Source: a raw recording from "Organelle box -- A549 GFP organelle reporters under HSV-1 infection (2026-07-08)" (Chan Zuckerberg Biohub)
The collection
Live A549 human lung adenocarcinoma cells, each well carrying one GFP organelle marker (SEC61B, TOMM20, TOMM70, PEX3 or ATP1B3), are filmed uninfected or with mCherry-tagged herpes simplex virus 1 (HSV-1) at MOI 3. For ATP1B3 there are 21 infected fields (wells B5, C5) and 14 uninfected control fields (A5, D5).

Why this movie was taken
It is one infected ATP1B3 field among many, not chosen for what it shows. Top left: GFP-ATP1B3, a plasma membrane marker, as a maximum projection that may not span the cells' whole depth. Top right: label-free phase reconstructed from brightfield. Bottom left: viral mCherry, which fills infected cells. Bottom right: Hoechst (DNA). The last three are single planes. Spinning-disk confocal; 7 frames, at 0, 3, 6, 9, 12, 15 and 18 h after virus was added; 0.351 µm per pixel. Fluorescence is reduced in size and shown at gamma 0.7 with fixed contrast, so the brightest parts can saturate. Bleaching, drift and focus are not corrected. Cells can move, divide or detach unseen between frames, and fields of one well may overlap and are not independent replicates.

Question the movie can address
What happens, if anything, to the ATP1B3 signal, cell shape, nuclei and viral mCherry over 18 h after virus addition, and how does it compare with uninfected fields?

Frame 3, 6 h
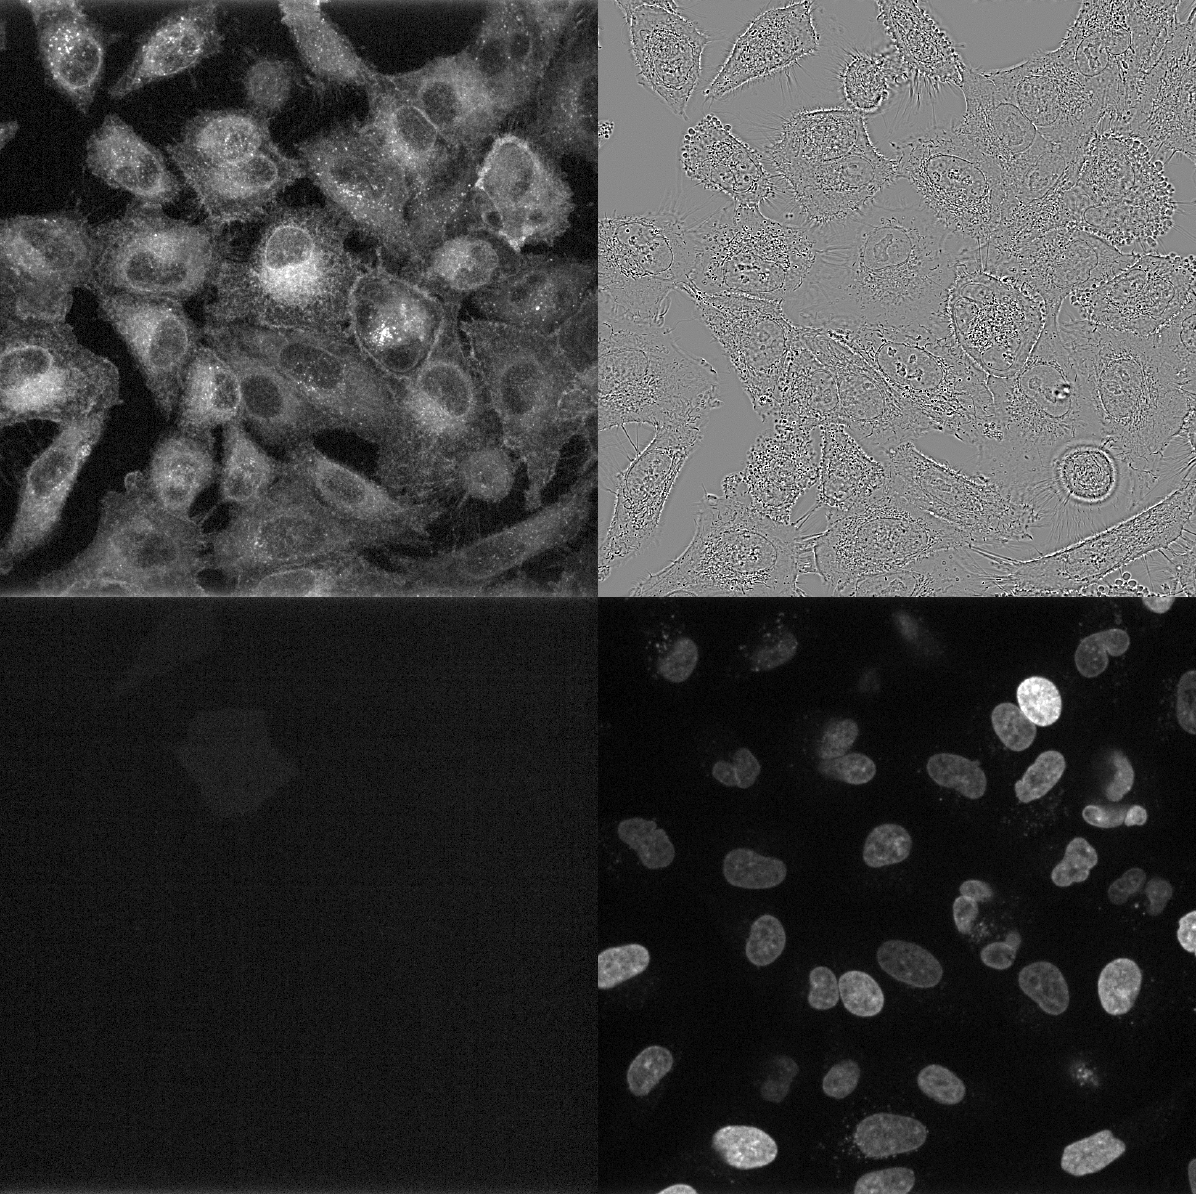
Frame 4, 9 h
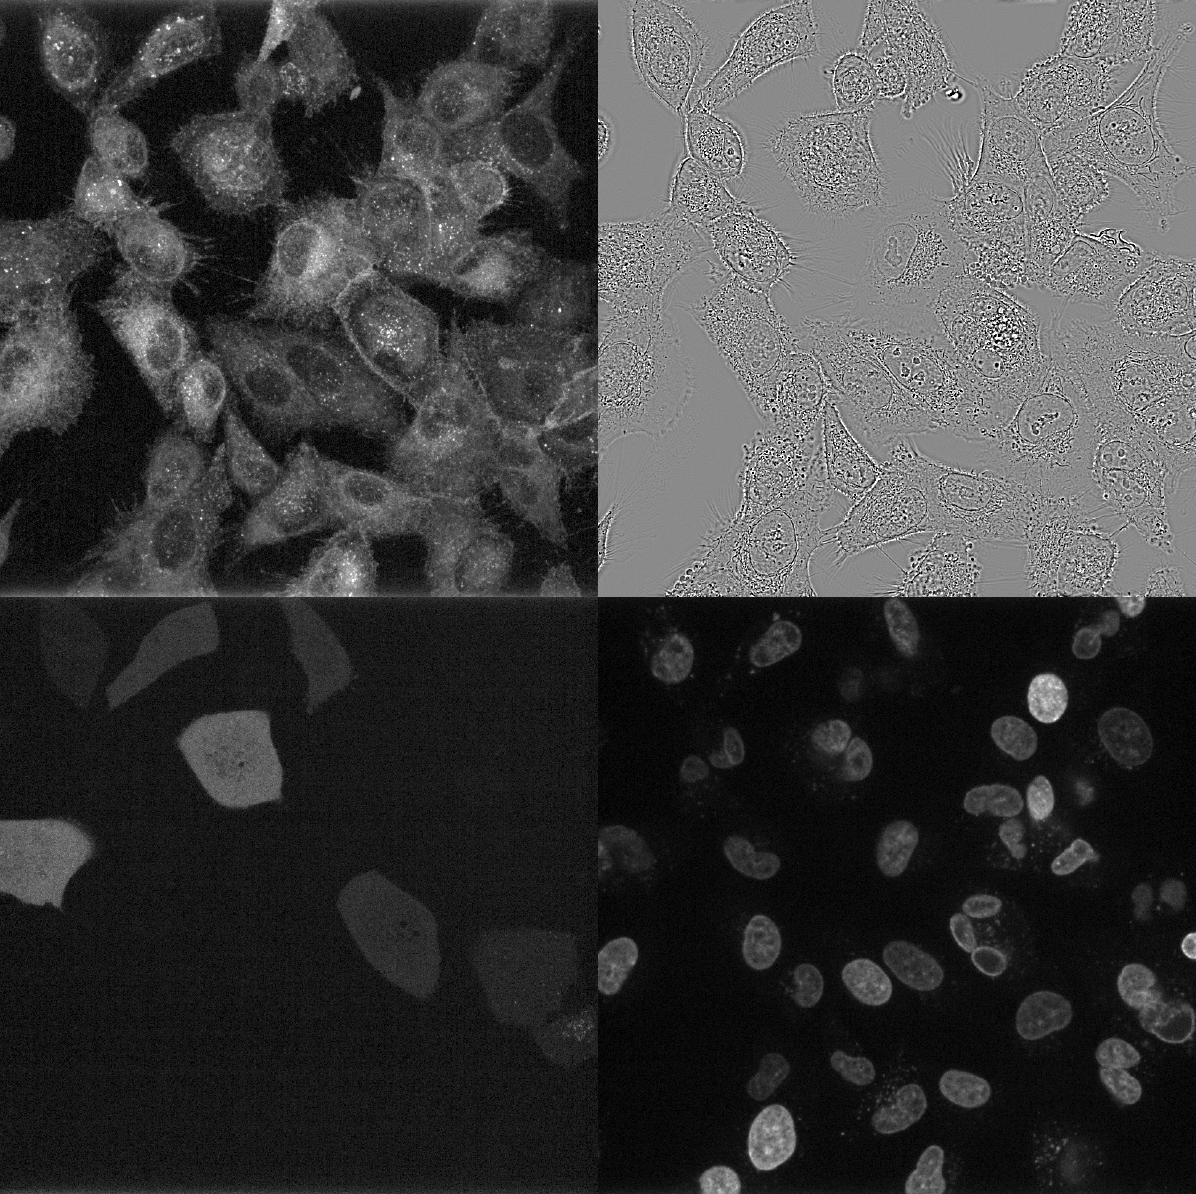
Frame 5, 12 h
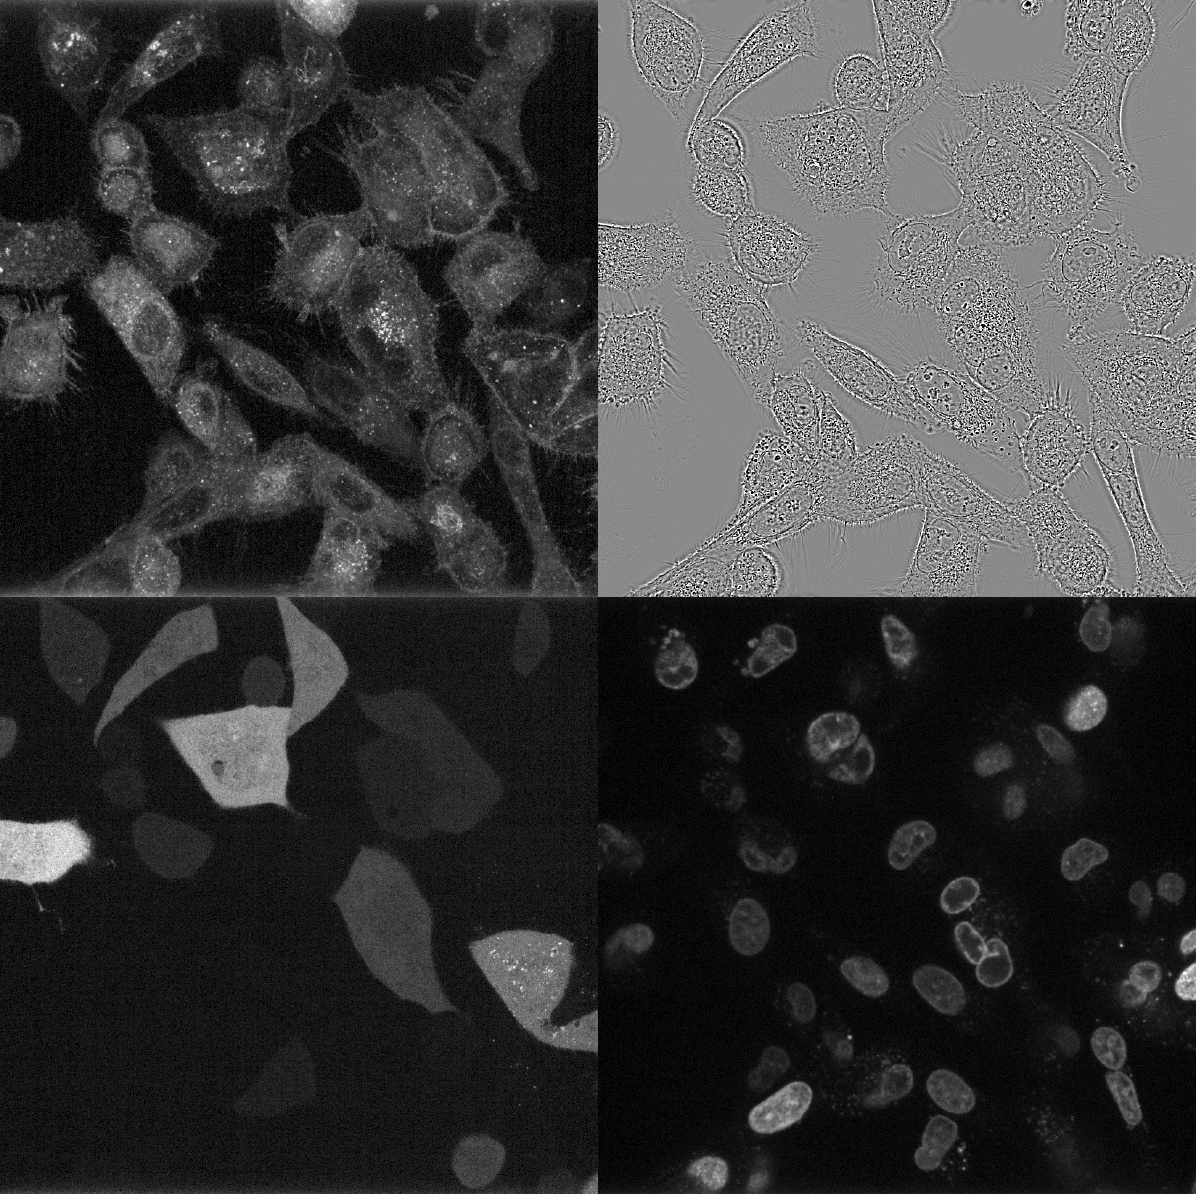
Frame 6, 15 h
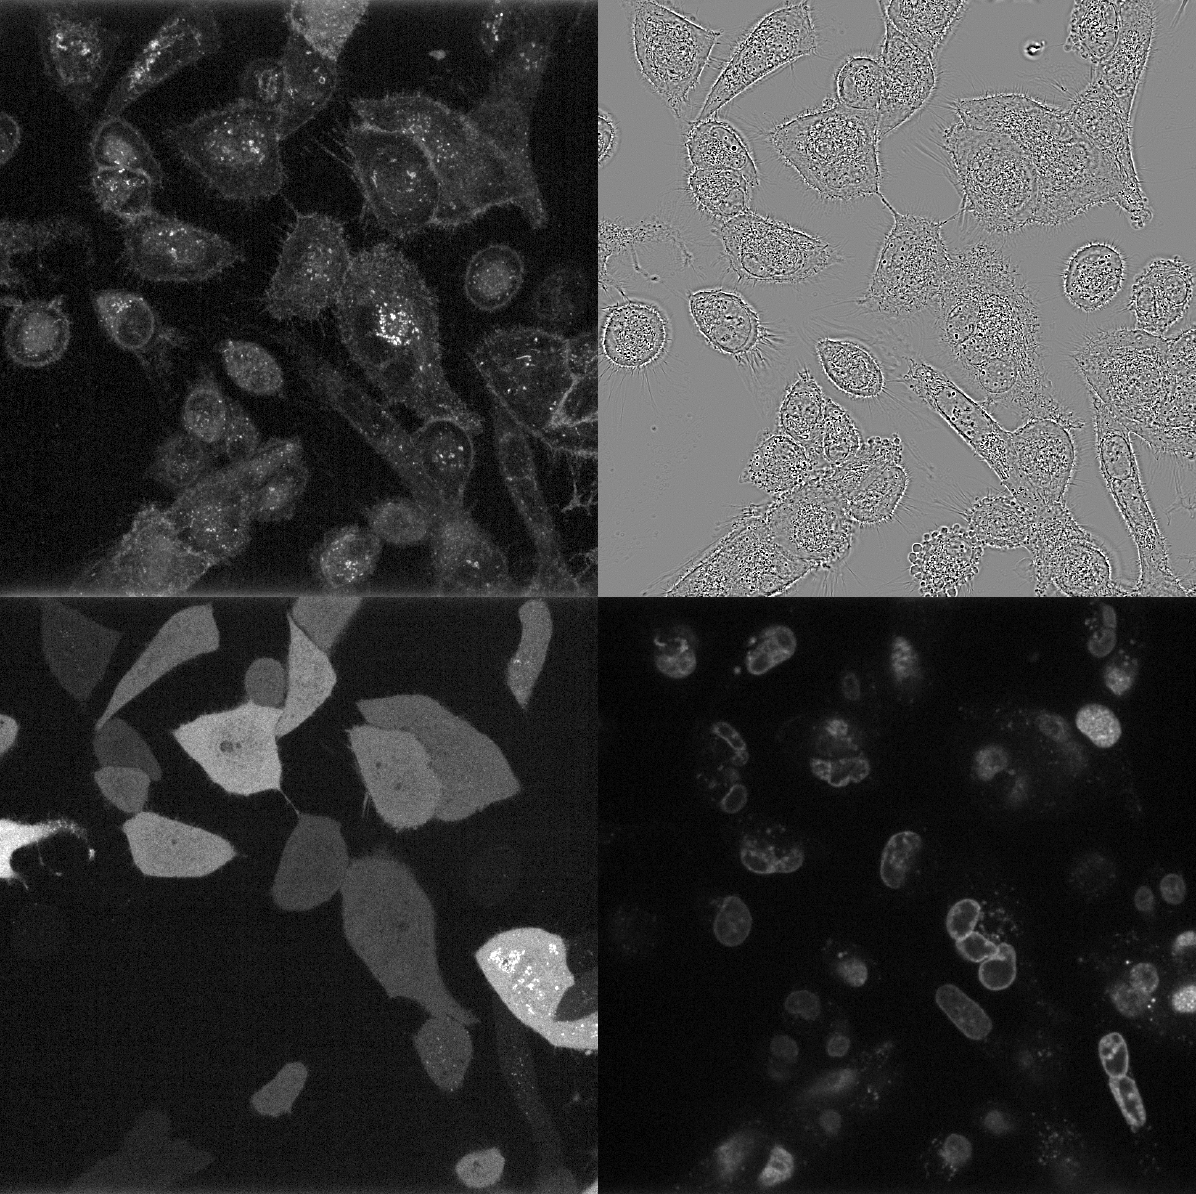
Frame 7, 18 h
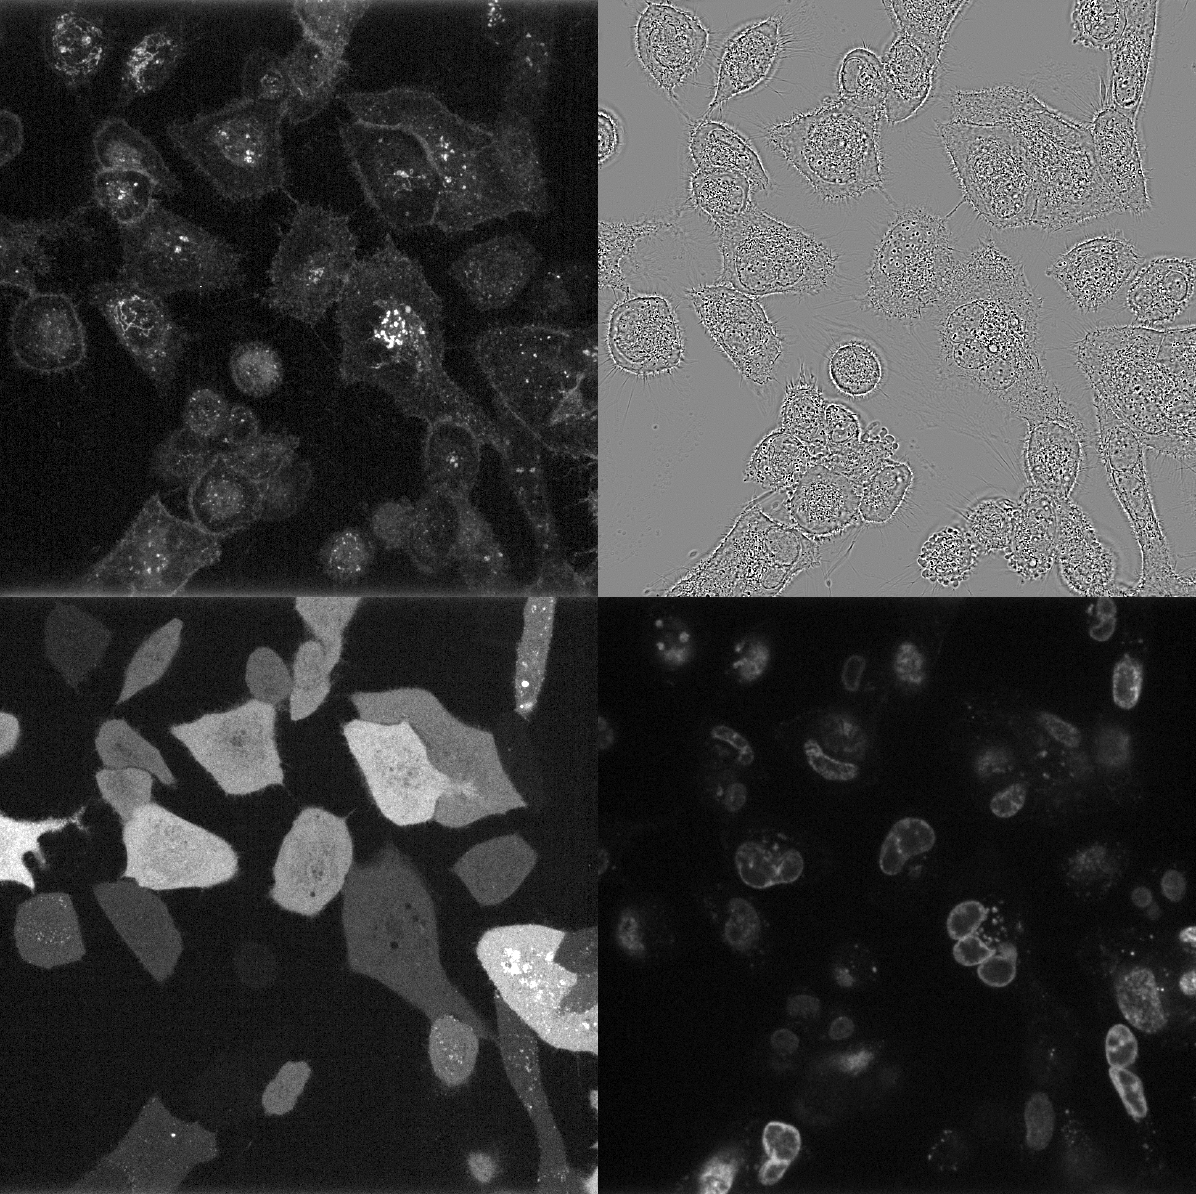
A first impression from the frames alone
Retraction and ATP1B3 dimming are field-wide and do not follow each cell's viral mCherry. Seen: the sheet opens at 6 h, when mCherry is faint in only about two cells, and diffuse ATP1B3 falls about as much in reporter-negative as in reporter-positive cells. From the notes: uninfected fields imaged alike close up and keep most of their signal. Inference: infection below detection, stalled infection, incoming tegument proteins (virion host shutoff protein enters with the particle), inoculum components or signals from infected neighbours could each act before or without reporter expression. A tegument effect would fit a uniform early loss, but the movie cannot separate these causes.

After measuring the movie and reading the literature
Membrane marker fades before viral reporter appears
In herpes-infected lung cell cultures a tagged sodium-pump subunit faded before the cell's red viral reporter appeared in 27 of 31 tracked cells, and also in all 7 tracked cells that never turned clearly red, which is probably ordinary early virus-induced shutdown seen before a slow reporter, though the cause was not tested.

What cannot be tested comes first. These movies hold no ICP4 stain, vhs mutant, inactivated virus, mock inoculum or second marker, so the cause stays inferred.

What is seen is that ATP1B3-GFP falls across whole infected fields. By 18 h the signal inside cells is 0.26-0.30 of its start in four infected fields and 0.73-0.86 in four controls. At 6 h field GFP is 0.73-0.75 of control, with mCherry on 0-3% of the cell area. In B5_13 the reporter lags and the GFP does not.

Single cells agree in the main. Of 31 tracked cells with a reporter onset, 27 dim past 0.6 of control level before it; none of the three with onset at 6 h do. All 7 complete tracks that never turn clearly red also dim, against 6 of 77 control tracks. If dimming were locked to each cell's reporter the slope of one time on the other would be near 1; it is 0.11 (CI -0.27 to 0.48), and simulated slopes of 0.5 and 1 would have been recognised. Of reporter-negative cells, 42 of 85 lie below the control range at 6 h and 43 of 54 at 9 h, unevenly by field.

Some results go the other way. At 12 h reporter-positive cells are dimmer (0.28 v 0.37), and both cells with onset at 18 h dim late. The clock is therefore approximate, and dimming is not wholly independent of the reporter. Retraction is field-wide, but in single cells negative cells barely differ from controls, and by 15 h positive cells are smaller. That half of the finding is not secured.

Could the imaging do this? Field totals in a maximum projection exaggerate loss as cells round. Medians inside cells show the same fall, saturation would hide loss rather than make it, and controls share bleaching. A minor focus effect remains possible, since Hoechst also drops.

The likeliest reading is early host shutoff with decay of existing protein, ahead of a slow reporter. Between 20 of 32 and 38 of 45 nuclei per field are above the mCherry threshold by 18 h, so most early negatives are probably infected. Faint mCherry in the rest was not demonstrated. PMC6070287 is the nearest opened paper: cells in shutoff with undetectable ICP4; vhs acts by 2 h. Extra degradation is open. Neighbour signals are disfavoured, not excluded. What is left as new is the live count for this membrane protein, with a practical warning: in the fields measured, mCherry-negative cells cannot serve as uninfected controls.

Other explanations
1. Active removal or degradation of ATP1B3 in addition to shutoff (about 35% contributes). For: short half-life; bright puncta persist while diffuse signal falls. Against: not separable here.
2. Contact or short-range signals from reporter-positive neighbours as main cause (about 5%). Against: no significant distance effect (n = 40 tracked negatives, rho 0.14, p = 0.40); B5_13 dims with few positives. For: all seven field-level tests lean the same way, strongest at 12 h in B5_6 and B5_13 (rho 0.41 and 0.36, p 0.09 and 0.07). A fast diffusing signal is not excluded.
3. Inoculum components or toxicity (about 10%). For: would give a common clock; no mock inoculum documented. Against: 62-84% of nuclei go on to express mCherry.
4. Projection, focus, bleaching (under 5% as main cause). A maximum projection undercounts rounded cells in field totals and may miss part of their depth. But in-cell medians show the same loss, and flat tracked cells dim. Saturation is at most 0.6% of pixels and commonest at the start, so it would understate loss. Bleaching is shared with controls. Hoechst also falls more in infected cells, so some focus contribution stays possible.
5. Undetected ordinary infection v abortive infection: the 7 never-red full tracks cannot be assigned; either is possible.
6. General loss of any GFP marker or of the tag's promoter: compatible with shutoff; other markers unavailable.

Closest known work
Nearest: PMC6070287 (passages read). Single-cell translation imaging in HSV-1/2 shows cells in strong shutoff with undetectable or low ICP4, dependent on vhs. Same: a host effect precedes detectable viral protein. Differs: fixed cells, new synthesis rather than a standing membrane protein, and reported recovery of translation.
PMC7925104 (passages read): vhs RNA loss up to about 30% per hour to 8 h, transcription down to 10-20%; bulk RNA, fibroblasts.
PMC6570482 (passages read): live ICP4-YFP HSV-1 at MOI 2; about half of cells ICP4-positive, most exposed cells carry some viral transcripts; no host membrane protein followed.
PMC7539533 (passages read): time-course and 6 h surface proteomes with general late downward shift; ATP1B3 not found in the text passages, tables not accessible.
PMC13644772 (passages read): pUL56 removes neuronal ion channels; no ATP1A/ATP1B passage returned.
PMC10317221 (passages read): ties cell rounding to late protein production.
PMC3838292 (not opened; abstract): vhs depletes tetherin.
Left as new: a live count of ATP1B3-GFP loss against each cell's own reporter onset.

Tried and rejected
- Hoechst rim/centre ratio as an independent infection mark: did not separate groups; it cannot say whether negative cells are infected.
- Sub-threshold mCherry in negative regions: no consistent excess over controls; background patchy, and main at 18 h (2.6 grey levels) lies near control extremes. So undetected infection is not shown directly.
- Distance to nearest positive cell: no significant link, hints at 12 h.
- Per-cell area (seeded watershed): too noisy to time retraction.
- Tracking: only 25 complete tracks in infected fields, favouring cells that stay put; 38 tracks of five or more frames either show onset or are full and never red. Only 1 of 45 positive links drops over 30%. Full-track-only slope 0.09, n = 18.
- The 3 h frame interval limits timing; simulation shows slopes of 0, 0.5 and 1 are still distinguishable, under assumed noise.

